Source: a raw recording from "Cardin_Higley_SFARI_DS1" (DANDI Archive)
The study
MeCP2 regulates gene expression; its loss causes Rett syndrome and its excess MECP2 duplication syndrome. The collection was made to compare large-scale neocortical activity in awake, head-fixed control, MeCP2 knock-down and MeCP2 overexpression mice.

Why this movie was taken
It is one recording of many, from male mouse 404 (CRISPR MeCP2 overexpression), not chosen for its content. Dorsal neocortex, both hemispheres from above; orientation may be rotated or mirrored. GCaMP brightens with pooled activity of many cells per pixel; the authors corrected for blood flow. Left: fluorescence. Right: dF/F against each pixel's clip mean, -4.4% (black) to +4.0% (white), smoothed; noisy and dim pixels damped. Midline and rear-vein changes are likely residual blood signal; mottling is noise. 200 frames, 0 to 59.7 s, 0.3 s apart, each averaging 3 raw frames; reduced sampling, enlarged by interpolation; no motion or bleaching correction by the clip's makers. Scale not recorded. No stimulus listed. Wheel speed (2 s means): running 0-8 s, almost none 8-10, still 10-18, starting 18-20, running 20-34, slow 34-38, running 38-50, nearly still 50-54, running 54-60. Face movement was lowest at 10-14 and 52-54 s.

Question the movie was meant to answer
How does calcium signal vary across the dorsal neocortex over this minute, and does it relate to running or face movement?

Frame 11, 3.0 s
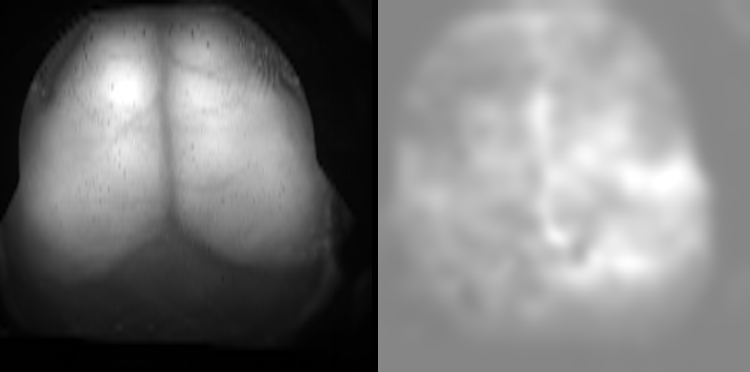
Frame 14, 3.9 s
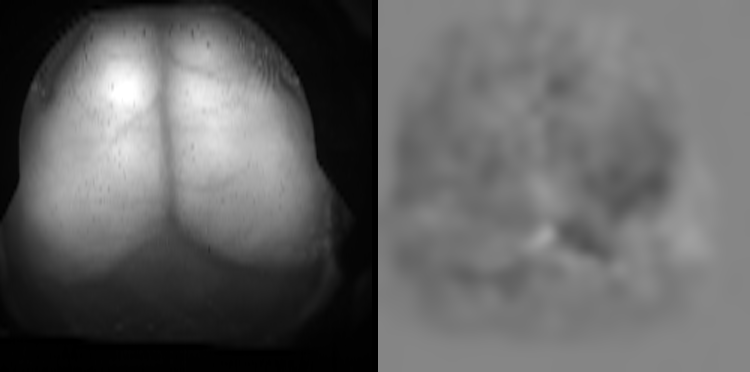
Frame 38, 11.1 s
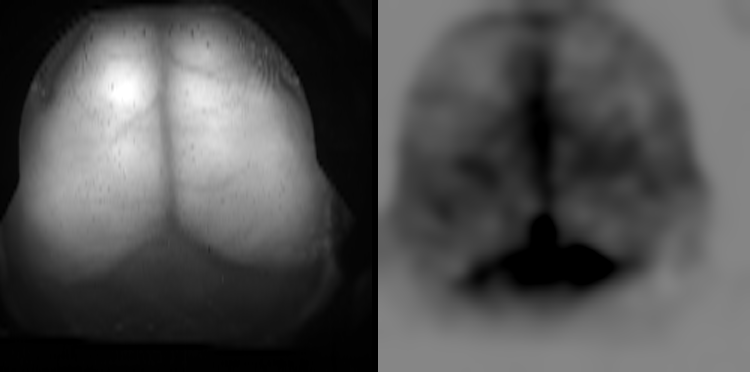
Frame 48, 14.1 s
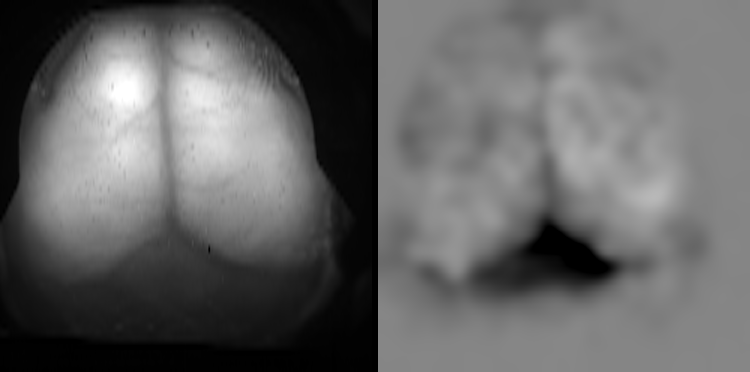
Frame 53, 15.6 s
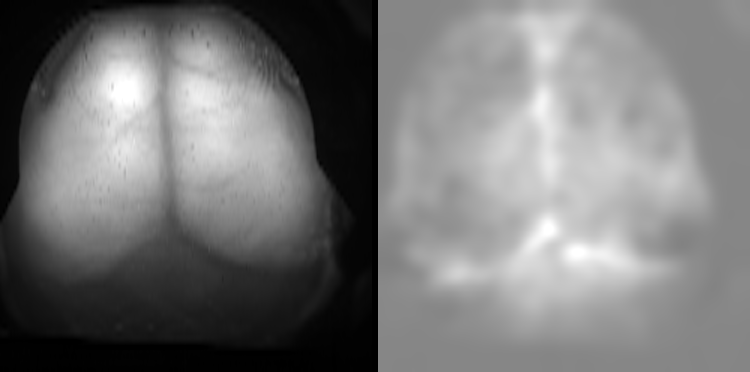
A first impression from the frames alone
Lateral activity alternates between hemispheres instead of being mirrored. Lateral bursts lead in one hemisphere at 2.4-3.0 s, near the mirror site at 5.4-5.7 s, in the first again at 14.4-15.3 s and 28.5-28.8 s, then opposite at 29.4 s, 34.5-35.1 s and 40.8 s. Spontaneous activity in dorsal cortex is usually strongly bilateral, so repeated one-sided leads of up to 2-3% are notable. One-sided whisker contact, head-fixed turning effort on the wheel, or weak or suppressive callosal coupling could each produce them. The count is small, so true alternation rather than chance is not established.

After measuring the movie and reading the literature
Occasional one-sided flashes in mostly mirrored brain activity
In an awake mouse whose two brain hemispheres mostly brighten together, a patch at the side of the cortex lit up strongly on one side only at three moments in a minute, but nothing shows that the sides take turns or that this is special to this mouse's altered gene.

The claim that lateral activity alternates between hemispheres does not hold. None of six movies shows it. In this movie four of eight side changes occur, against 3.1 in shuffled order (p=0.42); with more events at lower thresholds there are 14 switches in 26 and 19 in 44, about chance. The order at the lateral site changes with threshold.

What is seen is simpler. The hemispheres mostly brighten together: median left-right correlation is 0.92 near the midline and 0.86 laterally, and 4.9% of variance is antisymmetric. Three of the seven reported times are clearly one-sided: right at 2.7 s (2.8 vs 0.4%), left at 5.4 s (3.3 vs 0.5%) and right at 14.4 s (3.0 vs 0.3%). They are focal and last a few frames, with negligible image motion. The other four are weak or at the posterior edge, and a right-sided event at 50.4-50.7 s was missed. 'Lead' is mostly 'larger': the sides differ by at most one frame in the first two events.

Some measurements speak against even this modest reading. After correcting for having chosen the site, amplitude remains unusual (p=0.008) but the standardised maximum does not (p=0.129). Lateral asymmetry also correlates with rear-vein asymmetry (r=0.52), same sign in two of three events, so residual blood signal is not excluded. Left-right difference follows neither running nor face movement, though the bilateral mean does.

One-sided events pass the same threshold in four of five other movies, including the control; in two of these they are no larger than surrogates give. The knock-down's zero reflects its smaller signal, not proven symmetry; injected blobs show that the detector misses many events of about 2%.

The cause is untested. One-sided whisker, face or paw input to lateral sensory cortex is most plausible; area is inferred from position. One of three events coincides with rising face movement. Side-resolved video and an independent blood channel are needed. An MeCP2 or callosal effect has little support: the weak negative residual correlation appears in both clips of mouse 404, in neither of the other two overexpressors, and global regression favours it.

The averaging, smoothing and one-minute excerpt limit timing and event count, and could make a chance order look like alternation. The record reports no symmetry result; no source paper was found. The nearest paper opened, Shimaoka et al. 2019, already describes largely bilateral activity with a smaller unilateral part and symmetry falling away from the midline; whisker imaging shows crossed responses. Nothing new in principle remains.

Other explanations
(1) Internally generated unilateral activity: about 25%. FOR: no relation of R-L to coarse behaviour. AGAINST: 2-s, unsided behaviour cannot exclude one-sided movement.
(2) Residual blood, edge or motion artefact: about 15% for the three main events, over 50% for 34.5-35.1 s. FOR: lateral-vein asymmetry r 0.52, same sign in 2 of 3 events; strong vein swing at 14.1-14.4 s. AGAINST: 1 of 3 (5.4 s) has slightly opposite vein sign; focal patches do not follow visible vessels; tiny motion. A shared r could also come from real hemisphere-wide activity and smoothing.
(3) Weak/suppressive callosal coupling or MeCP2 effect: under 5%. FOR: residual lateral L-R correlation after global regression is negative in 2 of 2 movies of mouse 404 (-0.20, -0.19), and the control has the highest lateral homotopic r (0.92; others 0.81-0.89). AGAINST: 0 of 2 other overexpressors are negative (0.14, 0.29); global regression biases negative; behaviour, window and signal size are unmatched.
(4) True alternation: under 3%. FOR: R-L-R among the three largest. AGAINST: every switching test, checks.

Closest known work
NEAREST, opened (passages): PMC6510533, Shimaoka et al. 2019. Same: awake mouse widefield calcium and voltage, ongoing activity largely bilateral with a (L-R)/2 remainder, bilateral correlation falling with distance from midline (calcium rho -0.42), unilateral sensory responses riding on bilateral fluctuations. Differs: visual task and wheel holding, no MeCP2; passages read do not list spontaneous one-sided lateral bursts. Left as new: only three uncaptioned examples in one overexpressor clip, no new principle.
PMC6086870, opened (passages): whisker puffs give focal contralateral and more widespread ipsilateral responses; stimulus-evoked voltage, not spontaneous calcium.
PMC10731520, opened (passages): nothing found on hemispheric asymmetry.
PMC7213975, PMC5526895: not opened, abstract openings only; no hemispheric alternation there.

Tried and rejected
Alternation: shuffles and threshold sweeps, against. Motion as cause: rejected. Mirror misplacement: rejected for 3 of 3 main events. Tie to coarse behaviour: none. Site-corrected surrogates: mixed. Injected two-frame blobs: the detector recovered 28, 60, 84 and 88% at 1.5, 2.0, 2.5 and 3.0% peak in this movie, so about 2% events are often missed; in the knock-down 8, 48, 100 and 100%. Longest 404b asymmetry (frames 89-96) is a right-biased bilateral rise with a strong vein signal near running onset, not a clean repeat. Genotype: not testable with one clip per mouse (two for 404).
Processing: 3-frame averaging limits timing to 0.3 s; line skipping, smoothing and interpolation blur extent and could merge vein or edge signal into cortex, but would not by themselves create opposite-sided 2-3% events. Subtracting the clip mean sets the zero level, and a one-minute excerpt with so few events can make a chance order look like alternation.

